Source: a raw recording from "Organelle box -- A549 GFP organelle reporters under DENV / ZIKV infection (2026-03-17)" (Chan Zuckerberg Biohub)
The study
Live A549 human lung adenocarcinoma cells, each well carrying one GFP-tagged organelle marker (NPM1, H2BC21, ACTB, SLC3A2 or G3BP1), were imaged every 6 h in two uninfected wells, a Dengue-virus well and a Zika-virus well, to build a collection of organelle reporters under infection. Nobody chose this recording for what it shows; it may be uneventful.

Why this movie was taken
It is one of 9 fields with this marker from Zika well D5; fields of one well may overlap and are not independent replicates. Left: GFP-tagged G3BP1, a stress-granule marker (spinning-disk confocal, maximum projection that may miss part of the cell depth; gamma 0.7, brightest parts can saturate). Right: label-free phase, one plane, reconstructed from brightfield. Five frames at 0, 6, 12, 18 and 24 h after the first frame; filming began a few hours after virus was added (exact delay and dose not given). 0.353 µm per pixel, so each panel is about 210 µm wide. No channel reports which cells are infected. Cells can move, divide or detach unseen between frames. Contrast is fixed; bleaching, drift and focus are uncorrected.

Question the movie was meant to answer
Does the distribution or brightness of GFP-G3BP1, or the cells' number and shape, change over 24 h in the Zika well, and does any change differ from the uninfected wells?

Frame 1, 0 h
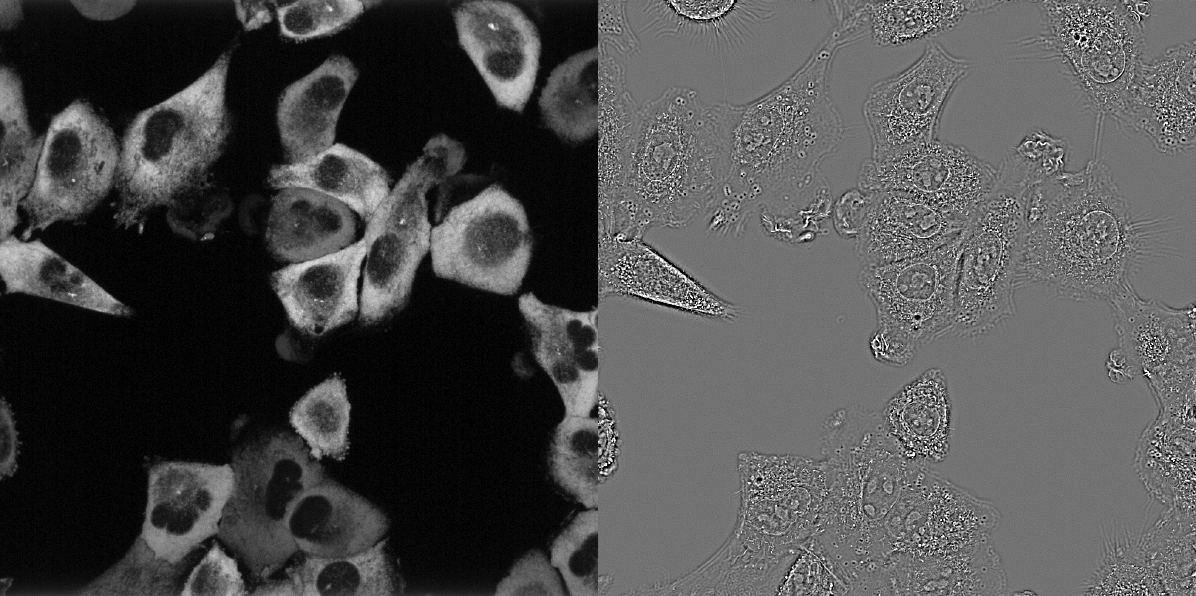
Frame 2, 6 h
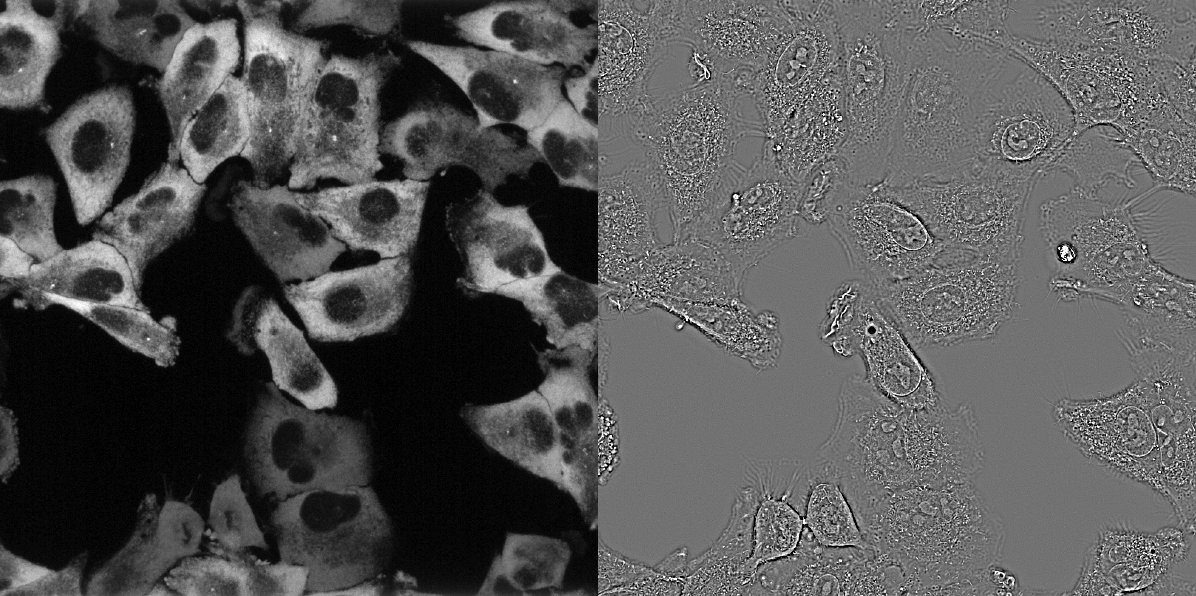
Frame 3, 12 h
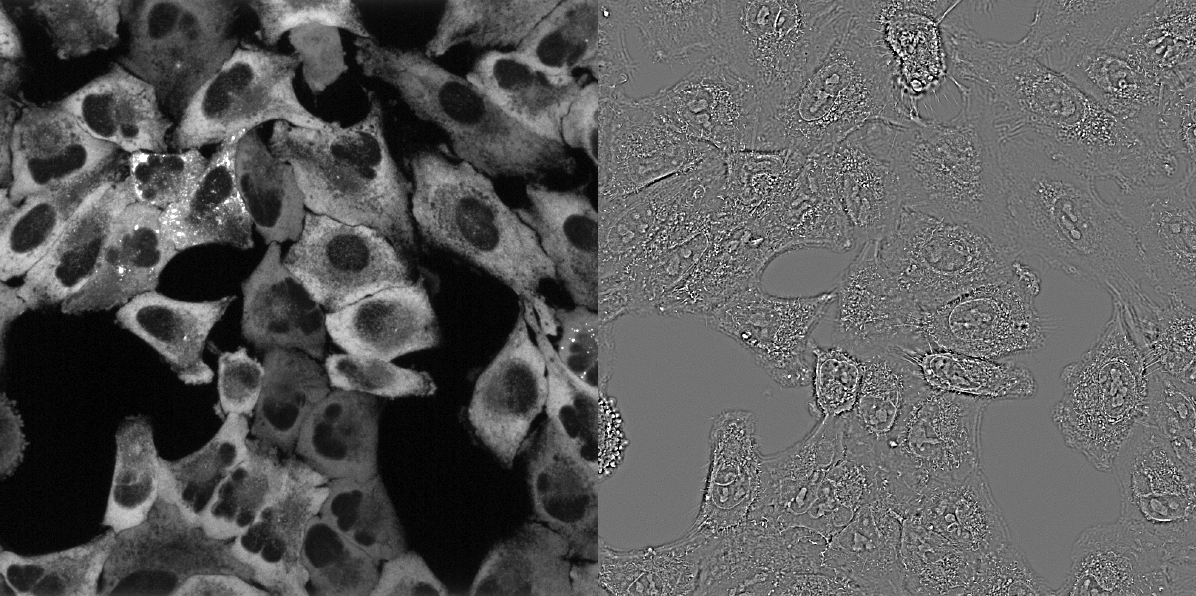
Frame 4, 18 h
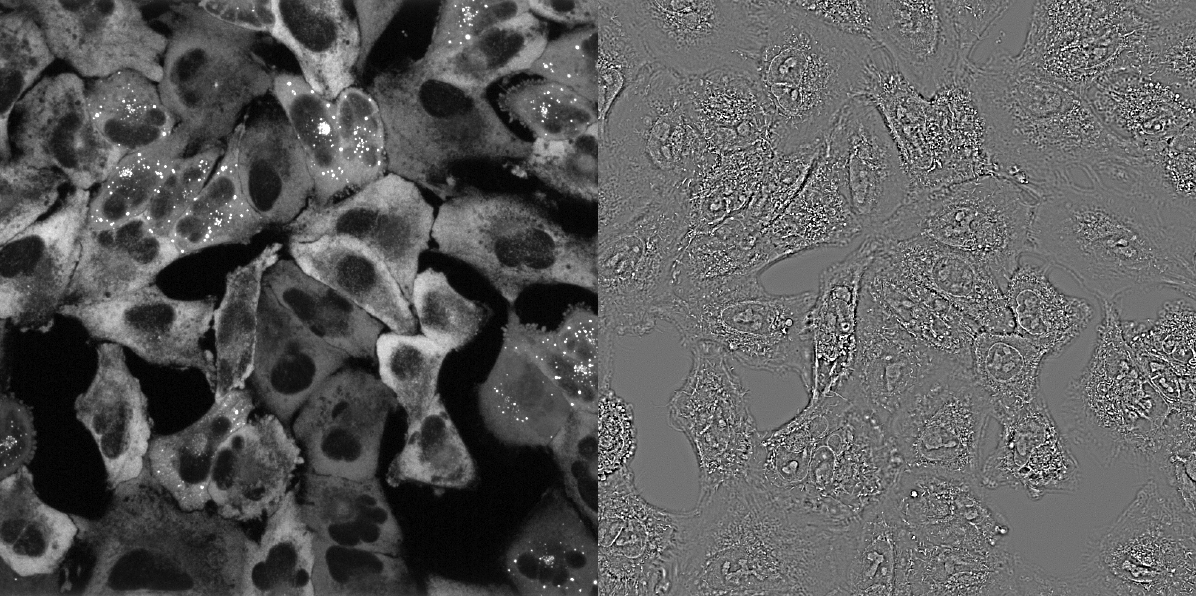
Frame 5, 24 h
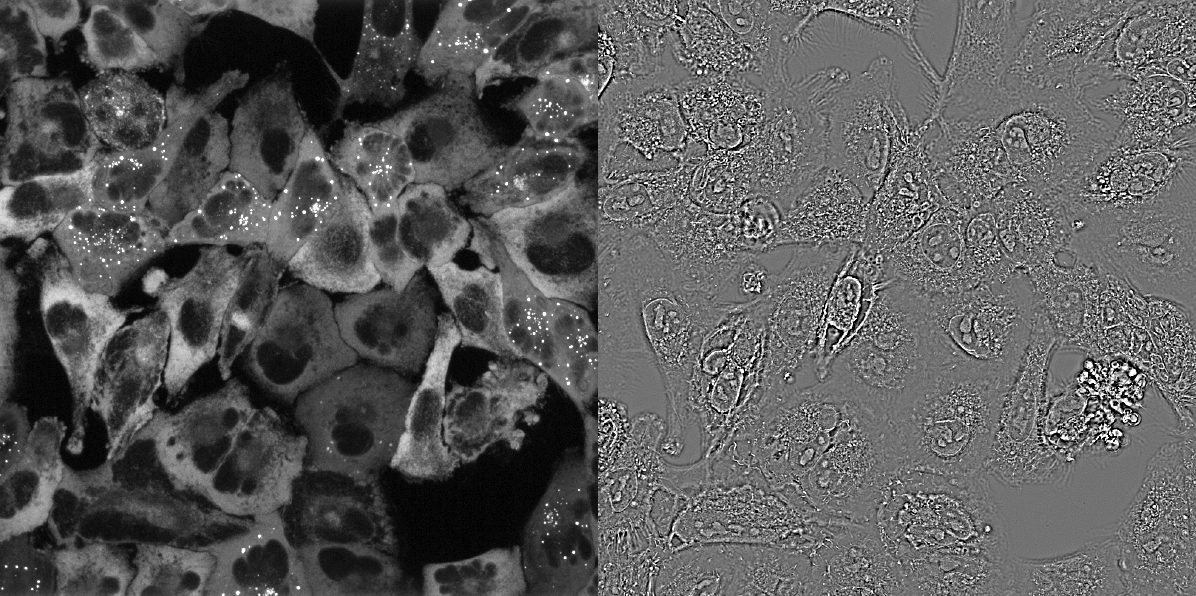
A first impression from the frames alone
G3BP1 condensates may change type, from irregular crowded granules to small round separate bodies. Seen: at 12 h two strongly responding cells hold crowded, irregular puncta of mixed size and keep dark, sharply outlined nuclei. At 18 and 24 h, punctate cells in the same patch hold small, round, well separated puncta, and no cell shows the 12 h form. Known: in A549 cells given synthetic dsRNA, RNase L produces small round G3BP1 bodies in place of classical stress granules [PMC7008361]. Inference: the same cells may pass from translation-arrest granules to RNase L-type bodies as mRNA decays, so two antiviral programmes would act in sequence in one cell. Alternatives are different cells with different fates, or irregular condensates relaxing into round ones. The six-hour gap prevents secure tracking.

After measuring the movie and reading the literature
Two forms of stress clumps in Zika-exposed cells
In lung cells from one Zika-infected well, a stress-granule protein is seen in crowded grainy clumps in a few cells and in small separate dots in many more, but none of the four clumped cells seen at 12 hours could be securely followed, so we cannot say that one form turns into the other.

The deciding tests are missing or failed. None of the four crowded cells seen at 12 h could be securely tracked, puncta shape did not differ, and nothing in the data marks infection, RNase L or PKR.

When a cell senses viral double-stranded RNA it can stop translation through PKR, which makes stress granules, or destroy mRNA through RNase L, which leaves smaller, rounder G3BP1 bodies. The first reader proposed that Zika-exposed A549 cells pass from the first to the second.

Two appearances are visible. At 12 h two touching cells carry crowded, partly merged G3BP1 over grainy cytoplasm; at 18 and 24 h cells in the same patch carry discrete bodies on smoother cytoplasm. In cells chosen by eye, six crowded cells were grainier than nine discrete-body cells (0.165 against 0.131, overlapping ranges). Nuclear to cytoplasmic GFP was lower in five crowded cells (0.20-0.25 against 0.22-0.59), but a sixth, with a covered nucleus, reads 0.68 and weakens this to about p=0.09, and one uninfected box reads 0.48. Discrete bodies rise in four Zika fields and one dengue field but hardly in the one uninfected field (main 19 to 268, dengue 30 to 179, uninfected 20 to 43).

The order is weaker than stated. Discrete bodies already exist at 12 h in all four Zika fields, and crowded cells recur at 18 and 24 h in ZIKV_5. The best case for passage is one cell: in ZIKV_5 the place of a crowded 12 h cell is later held by a discrete-body cell.

The projection matters. Maximum projection of a contracted cell could make separate granules look merged, and gamma, saturation and downsizing blur shape. It cannot create the bodies, since neighbours in the same frames lack them.

The nearest paper, PMC7008361, showed RNase L shrinking drug-induced granules to RNase L-body size and predicted that pathway timing decides the form, yet live A549 cells given synthetic dsRNA formed the bodies directly. Others call the forms generally mutually exclusive, place RNase L bodies in Zika-infected A549 cells and show G3BP1 entering the nucleus. What remains new is only the crowded form beside discrete bodies in live Zika-well cells, in one well.

My reading: the discrete bodies are probably RNase L-type (70%, inferred from appearance). Passage in some cells is possible (35%); a PKR-then-RNase L sequence is less likely (20%). Parallel fates explain the data about as well.

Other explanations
1. Parallel fates: some cells make stress granules, others form RNase L bodies directly, and crowded cells die, leave or revert. For: coexistence at 12 h; a crowded blebbing cell at 24 h; bodies form directly in live A549 cells after dsRNA. Against: ZIKV_5 place continuity, one cell. About 35%.
2. One condensate type relaxing or coarsening, with no change of programme. For: puncta shape and size indistinguishable. Against: smoother cytoplasm and mostly higher nuclear GFP in discrete-body cells, both with overlap. About 20%.
3. Cell thickness and projection: a maximum projection of a contracted, taller cell stacks granules so that they look crowded and merged. For: the ZIKV_1 12 h cell is rounded and the ZIKV_5 24 h cell shrunken. Against: main-field cell B is spread (area 5875 px). About 15% as main cause; probably contributes.
4. Reporter or imaging artefact unrelated to infection: the uninfected field stays almost free of bodies (20 to 43 detections). Under 5%, but only one uninfected field was opened.
Rivals overlap and need not sum to one.

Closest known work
PMC7008361 (opened) is nearest. Same: A549/U-2 OS cells, G3BP1, small RNase L bodies in place of stress granules; it tested conversion, showing that pateamine A-induced granules (U-2 OS) shrink to RNase L-body size in an RNase L-dependent way, and predicted that PKR/RNase L timing, virus and time decide the form. Different: synthetic dsRNA, not virus; live A549 cells formed only RNase L bodies, with no granules first. Left as new here: only the sighting of a crowded form alongside discrete bodies in live Zika-well cells; the order in one cell is untested.
PMC10830107 (opened): says granules and RNase L bodies are generally mutually exclusive; RNase L activates before or with PKR in A549.
PMC11234502 (opened): review; RNase L bodies in Zika and other flavivirus infections.
PMC9651596 (opened): RNase L drives G3BP1 into the nucleus.
PMC13336449 (opened): RNase L bodies in Zika/dengue-infected A549, by fixed-cell staining.
PMC7307175 (opened): RNase L products activate PKR granules, the opposite order.
PMC13426940 (opened): different adenovirus mutants give different granules; no conversion in the passages read.
PMC8177694 (opened): only references matched.
PMC6613768 (abstract only): Zika disrupts arsenite-induced granules.

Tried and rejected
First detector (difference of Gaussians, fixed threshold) caught cell edges (about 180 objects in uninfected frames), so its shape values are not used, although they leaned towards the reader's claim (solidity 0.75-0.89 crowded vs 0.83-0.95 discrete). The stricter detector separates late infected from uninfected frames but undercounts crowded granules and finds no shape difference. It does show the irregular share of larger puncta falling from 0.61 to 0.40 in the main field, but the frame-1 and frame-2 values (0.60, 0.56), before any response, are as high, so this is not evidence of a change. Tracking by nuclear shape, phase and the persistent gap failed. A cell with a few bodies at 12 h resembles a body-free cell at 18 h, hinting at reversal, not secure. Not run: tests of cause (no marker or knockout in the data), the second uninfected well, a blinded cell classification, raw z-stacks.

